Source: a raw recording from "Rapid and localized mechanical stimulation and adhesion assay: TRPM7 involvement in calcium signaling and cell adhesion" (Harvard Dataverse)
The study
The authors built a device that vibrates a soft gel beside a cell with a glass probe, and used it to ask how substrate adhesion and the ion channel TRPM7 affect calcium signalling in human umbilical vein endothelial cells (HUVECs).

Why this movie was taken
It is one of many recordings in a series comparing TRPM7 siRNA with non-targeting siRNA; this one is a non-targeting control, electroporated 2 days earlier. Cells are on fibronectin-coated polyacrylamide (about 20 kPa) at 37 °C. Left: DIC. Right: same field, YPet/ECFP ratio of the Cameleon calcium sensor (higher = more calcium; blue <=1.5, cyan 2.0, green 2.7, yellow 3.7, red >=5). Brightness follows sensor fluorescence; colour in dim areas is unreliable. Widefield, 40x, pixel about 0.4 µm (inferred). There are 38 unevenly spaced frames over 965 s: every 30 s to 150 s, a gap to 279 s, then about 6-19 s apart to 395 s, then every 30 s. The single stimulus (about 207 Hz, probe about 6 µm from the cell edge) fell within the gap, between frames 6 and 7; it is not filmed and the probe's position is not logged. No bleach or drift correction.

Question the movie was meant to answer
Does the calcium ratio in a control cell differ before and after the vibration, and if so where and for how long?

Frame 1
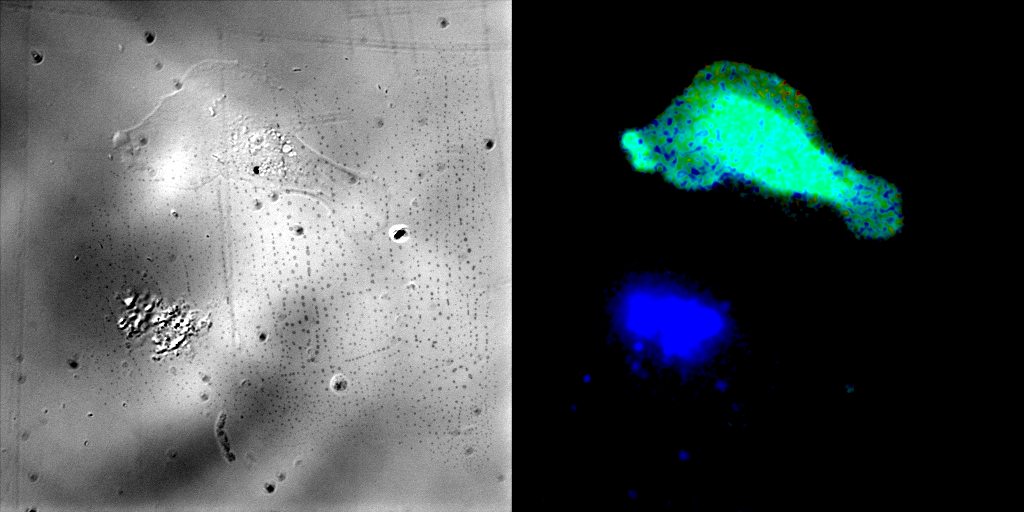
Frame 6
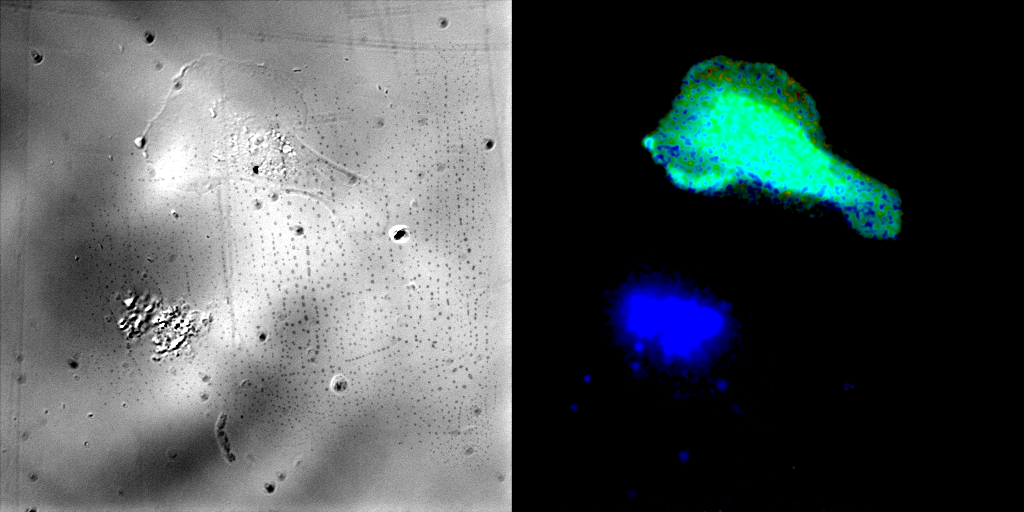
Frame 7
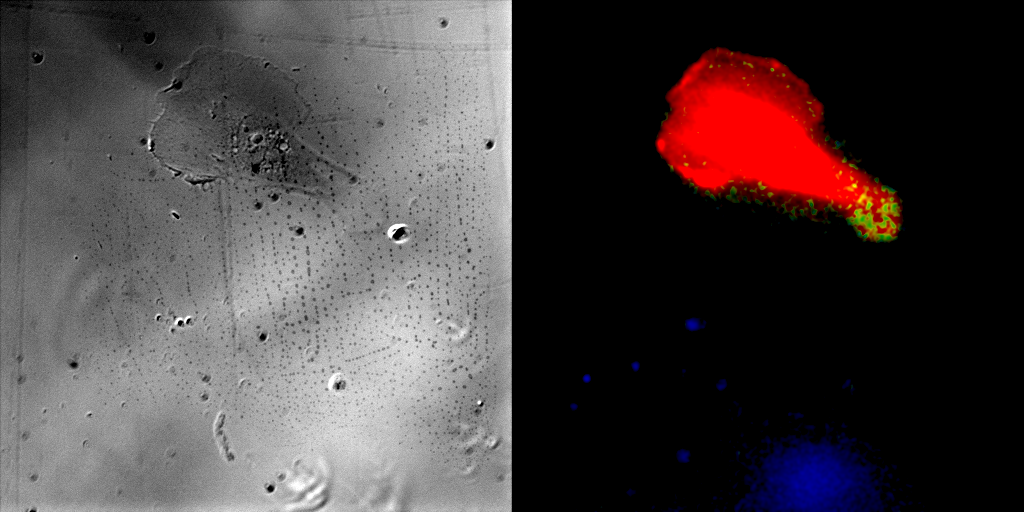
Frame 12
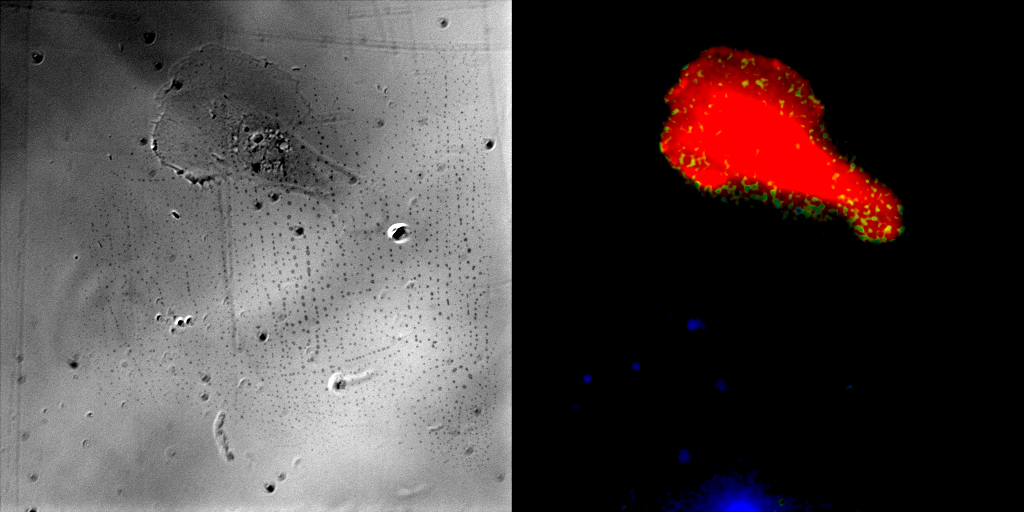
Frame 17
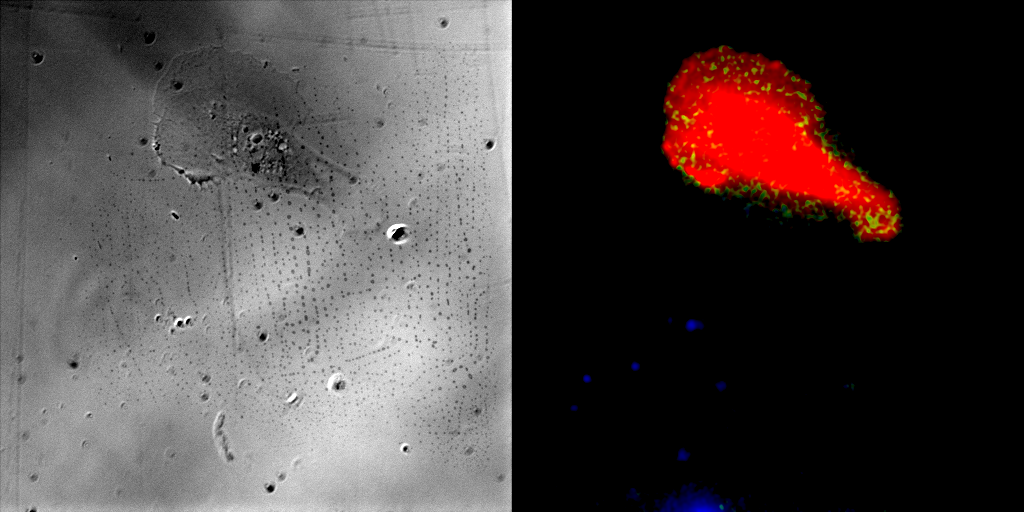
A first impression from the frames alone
The extension's tip reaches high calcium later than the rest of the cell. Seen: in the first post-stimulus frame the tip is still mixed at about 4, while the body and the equally dim outer lamella are at the ceiling. The tip joins them over the next one or two frames, 6 to 13 s later. Inference: this is the tail end of a spreading rise or of slow diffusion of calcium or IP3 along the narrow process, so the origin was probably away from the tip. An odd point is that the first post-stimulus frame may come long after the vibration. A front still travelling then implies that the rise began late in the gap or that spread into the extension is slow.

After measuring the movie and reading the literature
Calcium rise reaches cell's tail seconds later
In the first picture after the gel beside it was vibrated, the end of this blood-vessel cell's tail had only part of its calcium rise and caught up about 6 seconds later; this fits a signal spreading in from elsewhere in the cell, although its starting point was not filmed.

What could not be tested comes first. The probe's position and the stimulus time are not logged, the raw channels are not available, and only one frame catches the event. A whole-cell test of distance ordering was negative in this movie (rho 0.25), because most of the cell is already clipped at the display ceiling. The cause is therefore inferred.

The observation itself holds, in one cell and one frame. In frame 7 the tail tip averages 4.25 (CI 3.96-4.56), while similarly bright lamella and left-edge regions are 92-97% at the ceiling. By the next frame, 6 s later, the clipped fraction in the tip has risen by 0.52 [0.41, 0.63], with no increase in lamella or left edge; the next step adds nothing measurable. The ratio grades along the tail in frame 7 and this gradient is gone in frame 8. The catch-up thus takes one interval, not two.

Image processing is an unlikely source. The smoothing (1.5 px) is far smaller than the 45 px region, and drift and focus are stable. Clipping hides how high the body really is, and therefore the true size of the gap, but cannot lower the tip. Brightness in the tip rises 7.4% while left edge and lamella fall, as expected if the tip is still gaining calcium. A frame-specific ECFP haze cannot be excluded directly. A weaker across-tail gradient exists in frame 7, but persists in frame 8 after the tip recovers.

The best reading, about 80%, is that the tip was the last place reached by a rise starting elsewhere. Three of five other movies clearly show zones farther from a hot edge rising later, by 14 to 66 s. A fourth shows only a one-frame lag and the fifth barely responds. These tests are imperfect: the hot spot is chosen from the first frame, arbitrary centres match in 9%, 4% and 2% of cases, and pre-stimulus spots also score well in two of the three. The retracted left edge does not mark the probe, since it was retracting before the stimulus.

The reader's timing puzzle weakens: by protocol, imaging resumed immediately after the vibration. Diffusion, regenerative release and slow local response cannot be separated, and nothing shows that the tail itself slows the spread; three cells without such a tail lag as much or more.

The source paper reports weaker responses farther from the probe. The nearest paper, PMC3203865, plots near, middle and far time courses in similarly vibrated HUVECs and attributes far responses to store release. What remains is a brief timing detail from one cell.

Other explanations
1. Slower local influx, release or sensor response in the tip, with no travelling front: about 10%. Not excluded by one intermediate frame; the smooth along-tail gradient favours arrival.

2. Static regional difference hidden by the ceiling: about 5%. For: tip stays below lamella later (5.13 vs 5.79 in frame 12), and lamella is higher at baseline. Against: tip equals neck and left edge at baseline and again in frames 9-10.

3. Blue haze, background or exposure error in frame 7: about 4%. For: debris floats at lower right, and the lower side of the tail is somewhat lower. Against: the across-tail gradient persists in frame 8 when the tip has recovered; added ECFP would not explain the 7.4% tip brightness gain. Raw channels are not available, so ECFP-only haze cannot be excluded directly.

4. Shot noise: below 1% (CIs above).

5. Sequential YPet and ECFP exposure during a fast rise: can bias the value 4.25, but only if the tip is still changing.

6. Diffusion versus regenerative release: cannot be separated here.

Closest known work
Nearest: PMC3203865 (opened, long passages), same group, 2011. Same: HUVECs, calcium FRET sensor, gel vibrated beside the cell; Fig 2 caption says time courses are plotted for closer, middle and farther regions; 80% global and 20% local responses; significant signal over 50 µm from the site attributed to store release; thapsigargin and U73122 leave mainly local responses. Differs: horizontal vibration; no delay stated in the passages read. Left as new: only the timing of one tail tip over one 6 s interval.

PMC4422584 (opened, passages): gradient with distance, no timing found.

PMC3531288 (opened, passages): mechanically stimulated human endothelial chains, about 17 µm/s; a wave between cells, not within one.

PMC7506572 (opened, passages): calcium FRET with focused ultrasound; no within-cell spread found.

PMC4337650 (abstract only): laser-tweezer force and ER calcium release in stem cells.

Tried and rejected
Tile-based ordering in the main movie: negative (rho 0.25; 63% of arbitrary centres as good), limited by clipping.

Left-edge retraction as a probe marker: rejected, since it predates the stimulus.

Fall of the left-edge ratio between frames 7 and 8: not shown in ratio (clipped fraction +0.02 [-0.04, 0.09]); only its brightness falls.

A 10-50 s lag as typical: rejected for D2-C6, where it is one frame.

Front speed: only a lower bound of about 3 µm/s (about 45 px in 6 s at an inferred 0.4 µm per px), and only if there is a front.

Tip mask in frames 30-38: discarded, as the tail had retracted out of it.

